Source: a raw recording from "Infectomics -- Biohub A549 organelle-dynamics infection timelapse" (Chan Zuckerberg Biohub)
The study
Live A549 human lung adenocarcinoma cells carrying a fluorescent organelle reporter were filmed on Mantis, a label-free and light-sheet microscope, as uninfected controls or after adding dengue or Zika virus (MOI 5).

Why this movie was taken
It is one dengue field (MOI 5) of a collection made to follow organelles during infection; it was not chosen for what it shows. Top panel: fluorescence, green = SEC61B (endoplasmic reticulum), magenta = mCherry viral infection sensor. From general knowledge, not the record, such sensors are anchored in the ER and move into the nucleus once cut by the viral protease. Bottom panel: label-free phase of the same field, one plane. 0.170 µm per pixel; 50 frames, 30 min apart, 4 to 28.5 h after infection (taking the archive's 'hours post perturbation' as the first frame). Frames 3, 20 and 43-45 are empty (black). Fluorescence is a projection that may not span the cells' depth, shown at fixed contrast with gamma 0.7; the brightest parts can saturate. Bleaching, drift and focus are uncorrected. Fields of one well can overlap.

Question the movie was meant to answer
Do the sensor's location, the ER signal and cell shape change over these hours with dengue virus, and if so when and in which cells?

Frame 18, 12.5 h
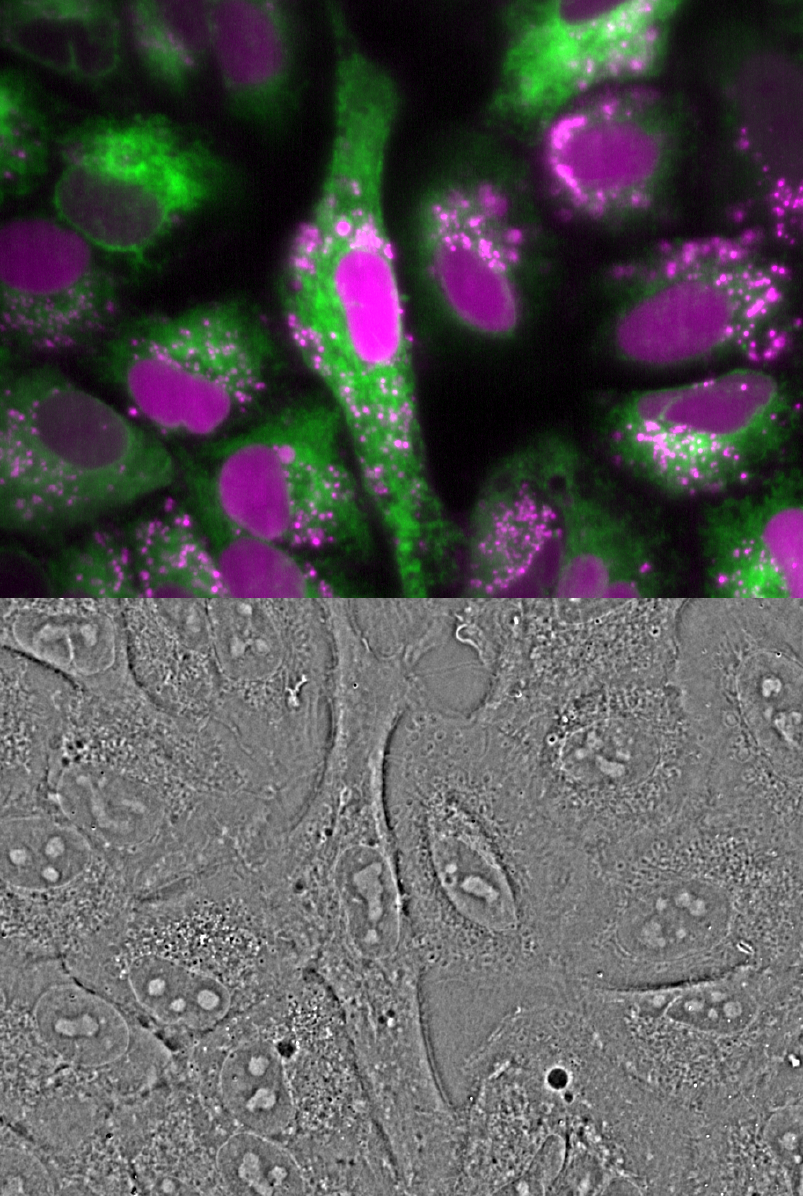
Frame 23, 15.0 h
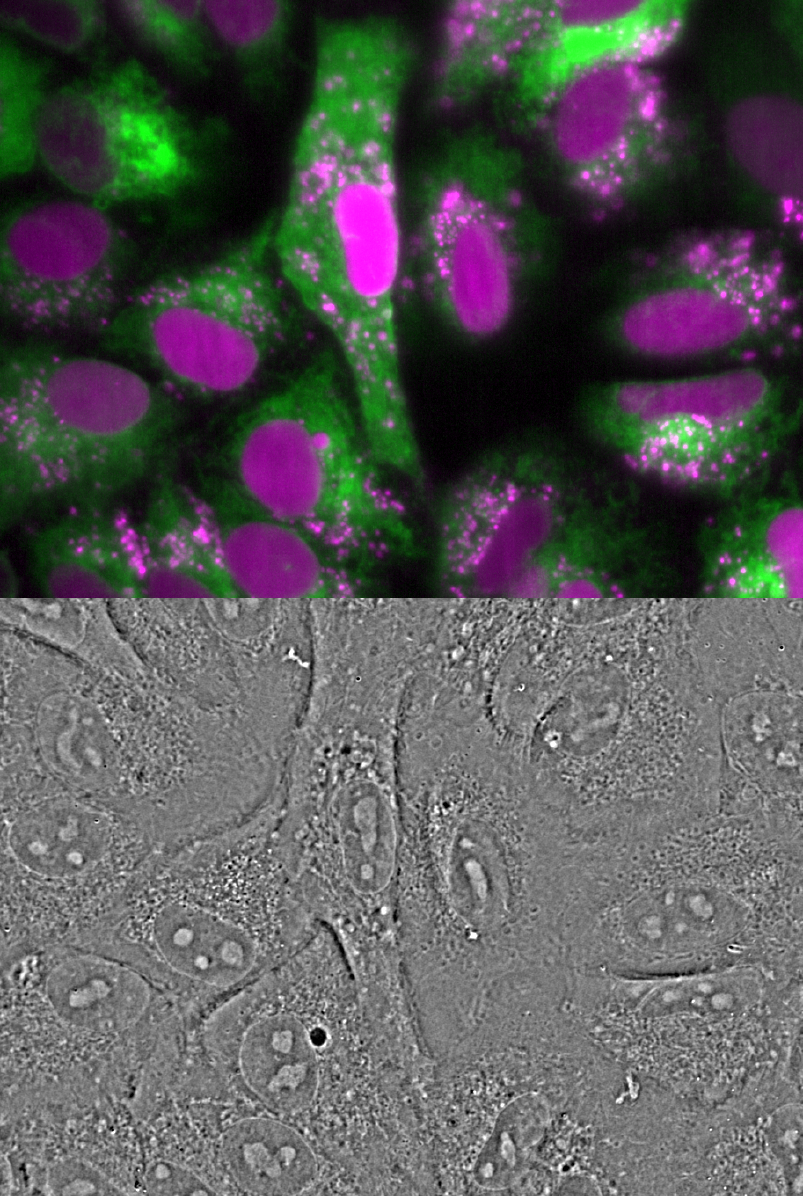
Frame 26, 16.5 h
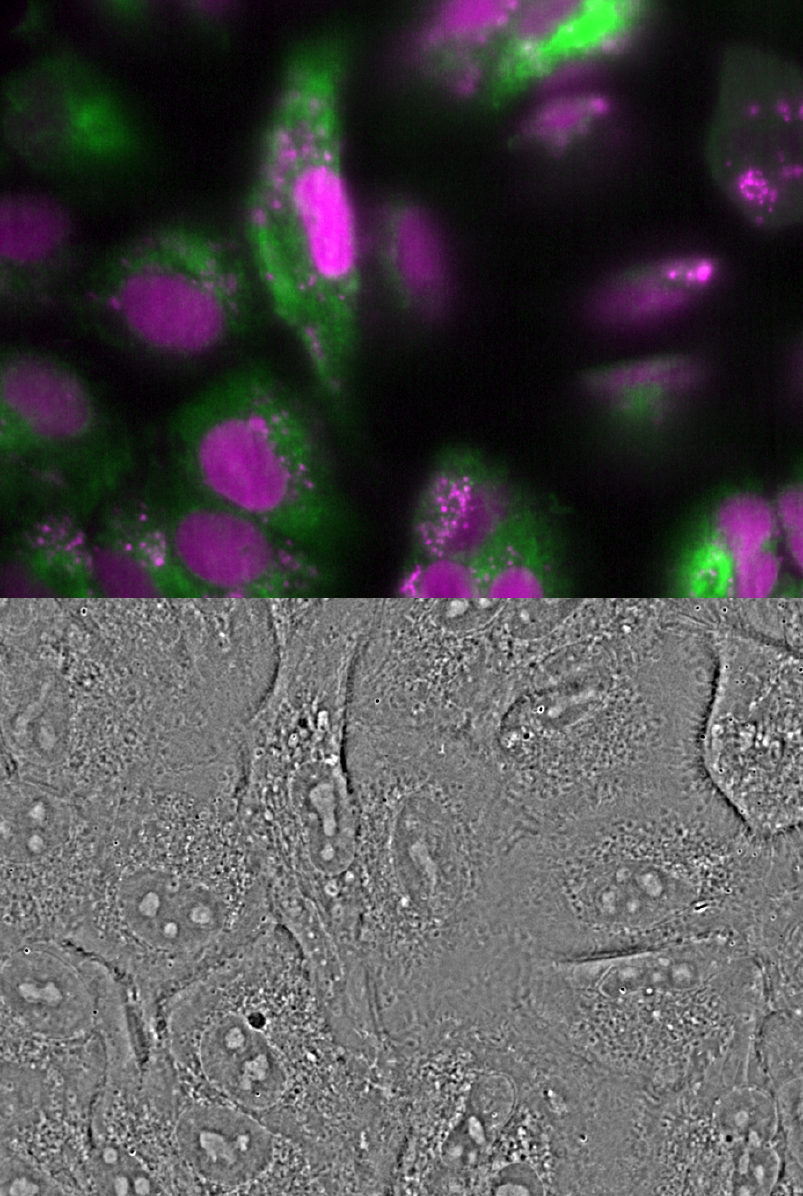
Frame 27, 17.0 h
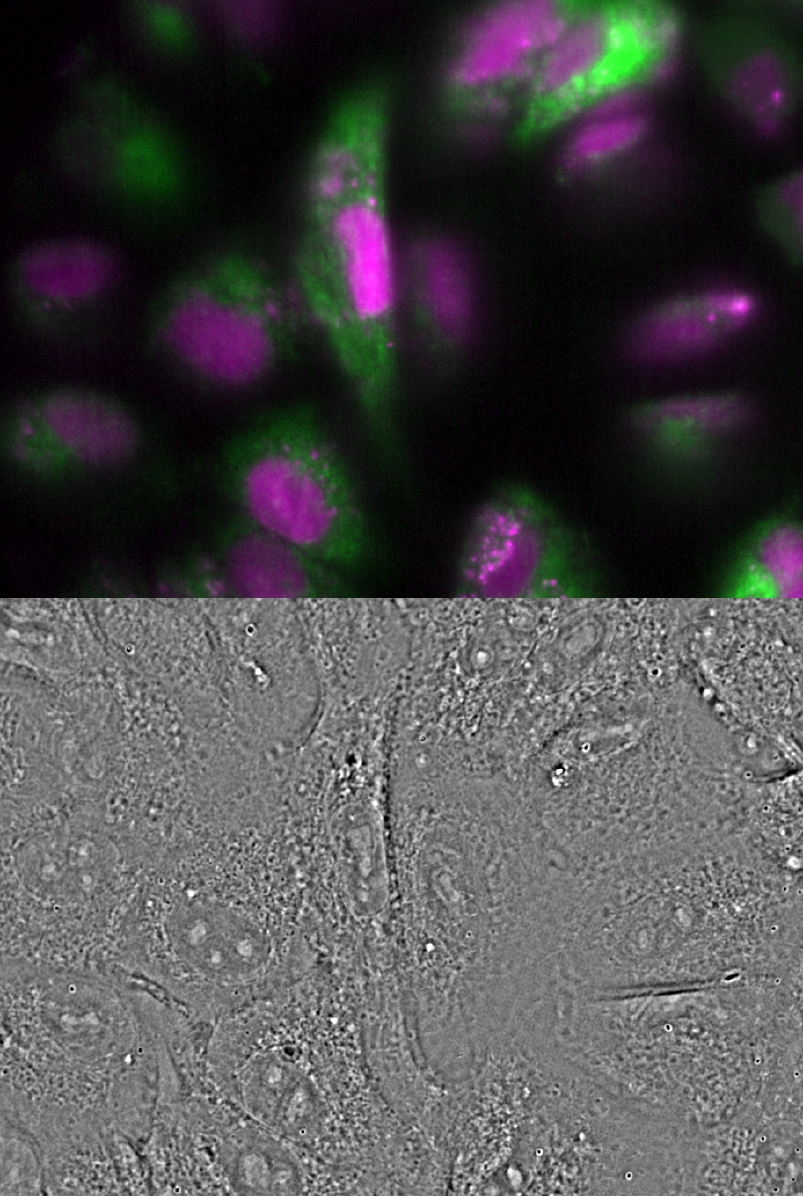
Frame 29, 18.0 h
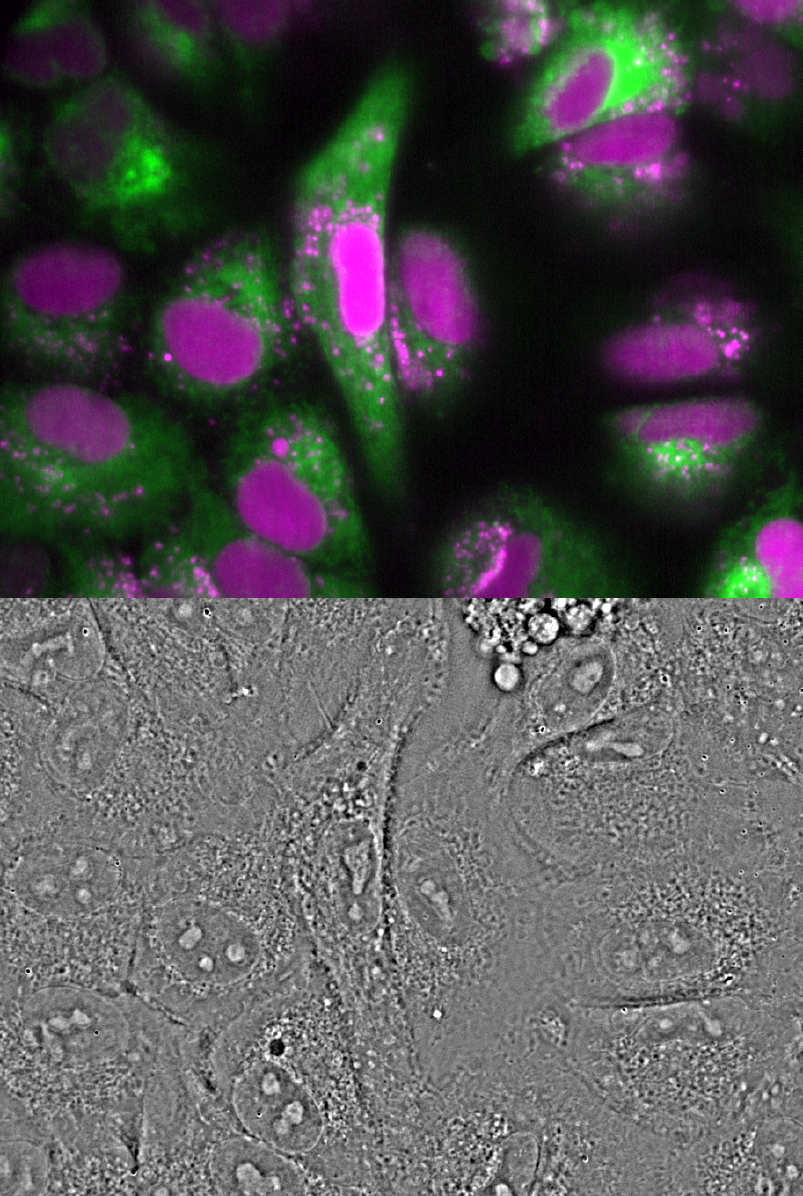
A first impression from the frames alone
Loss of a compact juxtanuclear ER focus comes hours before collapse; cells that keep the mass survive. Seen: the low-sensor cell gathers SEC61B into a compact focus from about 11.5 to 12.5 h, loses it between 19 and 19.5 h, and collapses at 24 h. The cell beside the lower-right candidate holds a focus through about 20.5 h and still a smaller spot at 24 h. It is diffuse by 26.5 h and the cell collapses at 28 h. The SEC61B-bright cell and the lower-right candidate keep dense ER masses and are intact at 28.5 h. Inference: if the masses are replication-associated ER, their dispersal could mark a late stage such as ER stress or microtubule or centrosome change that precedes death by a few hours. The notes treat the focus, its dispersal and the deaths as separate events. There are only four cells, and the newcomer survives without a mass, so chance is a serious alternative.

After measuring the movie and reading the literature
Losing the dengue ER clump rarely predicts death
In dengue-infected cells the endoplasmic reticulum gathers into a clump beside the nucleus and can spread out again within about half an hour to two hours, but in three overlapping-capable fields of one well 5 of 8 cells that lost the clump were still alive when filming ended, so the loss is not a reliable sign of coming death.

Dengue virus pulls the endoplasmic reticulum (ER) into a dense body beside the nucleus. The first reader proposed that losing it heralds death within hours and that keeping it goes with survival. That is not supported, though a weak link cannot be excluded.

In three fields of one well I scored eight clear dispersals by hand: two died within 6 h, one at 10.5 h, five were intact at the end. Of twelve cells that kept a mass, two collapsed with it and ten were intact. Three of eight against two of twelve leans the reader's way but is not significant (P = 0.35; within 6 h, P = 1.0). Three more cells died without an evident compact focus. A cell with a small focus, excluded from the eight, lost it just before collapse. The decisive tests, blinded survival analysis over independent wells and viral or stress markers, could not be run.

The two events that the reader saw are real. In the low-sensor cell the ER condenses from about 11.5 h into a clump or ring, which vanishes between 19.0 and 19.5 h; the cell is blebbing at 24 h. The cell beside the candidate shrinks its mass to a spot by 24 h and collapses by 28 h.

Could the projection have made this? The fluorescence is a projection that may miss part of the cell, and several dispersals follow a shared defocus. Against that, in the same frames persisting foci kept their peak, while the low-sensor cell and cells D and E lost 37-45% of peak brightness with only 0-10% less total signal. Cell A also lost 27% of its total, so a plane shift may contribute there. No temporal averaging was added by me; raw z-stacks would settle it. Saturation hides changes in the brightest cell.

Foci appear in all four dengue movies examined and not comparably in two uninfected ones. Shape and position resemble the toroidal ZIKV and DENV viroplasm of PMC8699624, and formation resembles the perinuclear compartment filmed in PMC10754076. That identity is inferred; no viral marker was imaged, and the cause of dispersal is untested.

What remains as possibly new is narrow: in one well, such a mass can become uniform ER within 0.5-2 h, and in one of eight cases re-form, while the cell lives on. The record has no paper, and I found no report of this in the passages read or searches made.

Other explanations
1) Dispersal marks a late stage that modestly raises the risk of death over about 10 h (20%). For: 3/8 against 2/12, and G. Against: P = 0.35; 5 of 8 alive at the end. Test needed: blinded survival analysis over all dengue fields; could not be done with these few censored cells.
2) Dispersal specifically precedes death by a few hours (about 4%). Against: 2 of 8 within 6 h, against 2 of 12 keepers dying (P = 1.0); 0 of 6 in sibling fields.
3) Focal plane or cell flattening instead of ER change. For: several dispersals fall at frames 30-32 just after the shared defocus at 26-29, when cells look flatter; A also lost 27% of total signal. Against: in the same frames other foci kept their peak while the low-sensor cell, D and E lost 37-45% with total signal down only 0-10%. Raw z-stacks are needed to settle it.
4) Mitosis: one cell in field_C_4_002001 loses its mass at division (frame 31) and daughters have masses by frame 33; the eight tallied cells were not seen dividing.
5) Bleaching: unlikely; abrupt and not shared by neighbours.

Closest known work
Nearest: PMC8699624 (opened at search terms): toroidal juxtanuclear ER viroplasm, bean-shaped nucleus, centrosome at core, microtubule dependence; ZIKV in SNB19 cells and DENV2. Same: shape and position. Differs: no spontaneous dispersal or death link in the passages read.
PMC10754076 (opened at search terms): live ZIKV-infected HeLa; ER clusters merge into a perinuclear main compartment, DENV also perinuclear. Same: formation. Differs: small peripheral clusters disappear as the central one forms; no loss of the central one found in the passages read.
PMC9640912 (opened at search terms): DENV live imaging, U2OS, cleavable ER reporter; perinuclear ER signal rises over 20 h. Differs: no focus loss or death described in the passages returned.
Not opened (abstract openings only): PMC7708840 (ZIKV dense tubular ER matrix); PMC4823927 and PMC3847886 (dengue ER stress and death).
Left as possibly new: abrupt dispersal, and once re-formation, of the mature mass in cells that live on.

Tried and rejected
Blob counter: at >2.3 separates dengue from uninfected, but counts dead-cell fragments late, and B2 is already raised early (0.5-0.75 per frame at frames 1-16); at >1.9 the main movie starts at 4.3, so that threshold is not specific. Not used for dispersal. Compactness in fixed windows: inflated by defocus and neighbours (F up to 10 at frames 37-38 is contamination); fails for C, G and the saturated top cell. Fine-detail index: ambiguous, because green detail itself falls as the ER smooths (low-sensor cell 0.092 to 0.070), so it is not an independent focus check; the same-frame persisting foci are the better control. B2: foci and deaths present but focus shifts prevented a per-cell tally. Comparison of dispersers with keepers: not significant and in the reader's direction. A proper hazard analysis, viral or ER-stress stains, z-stacks and Zika fields could not be tested.

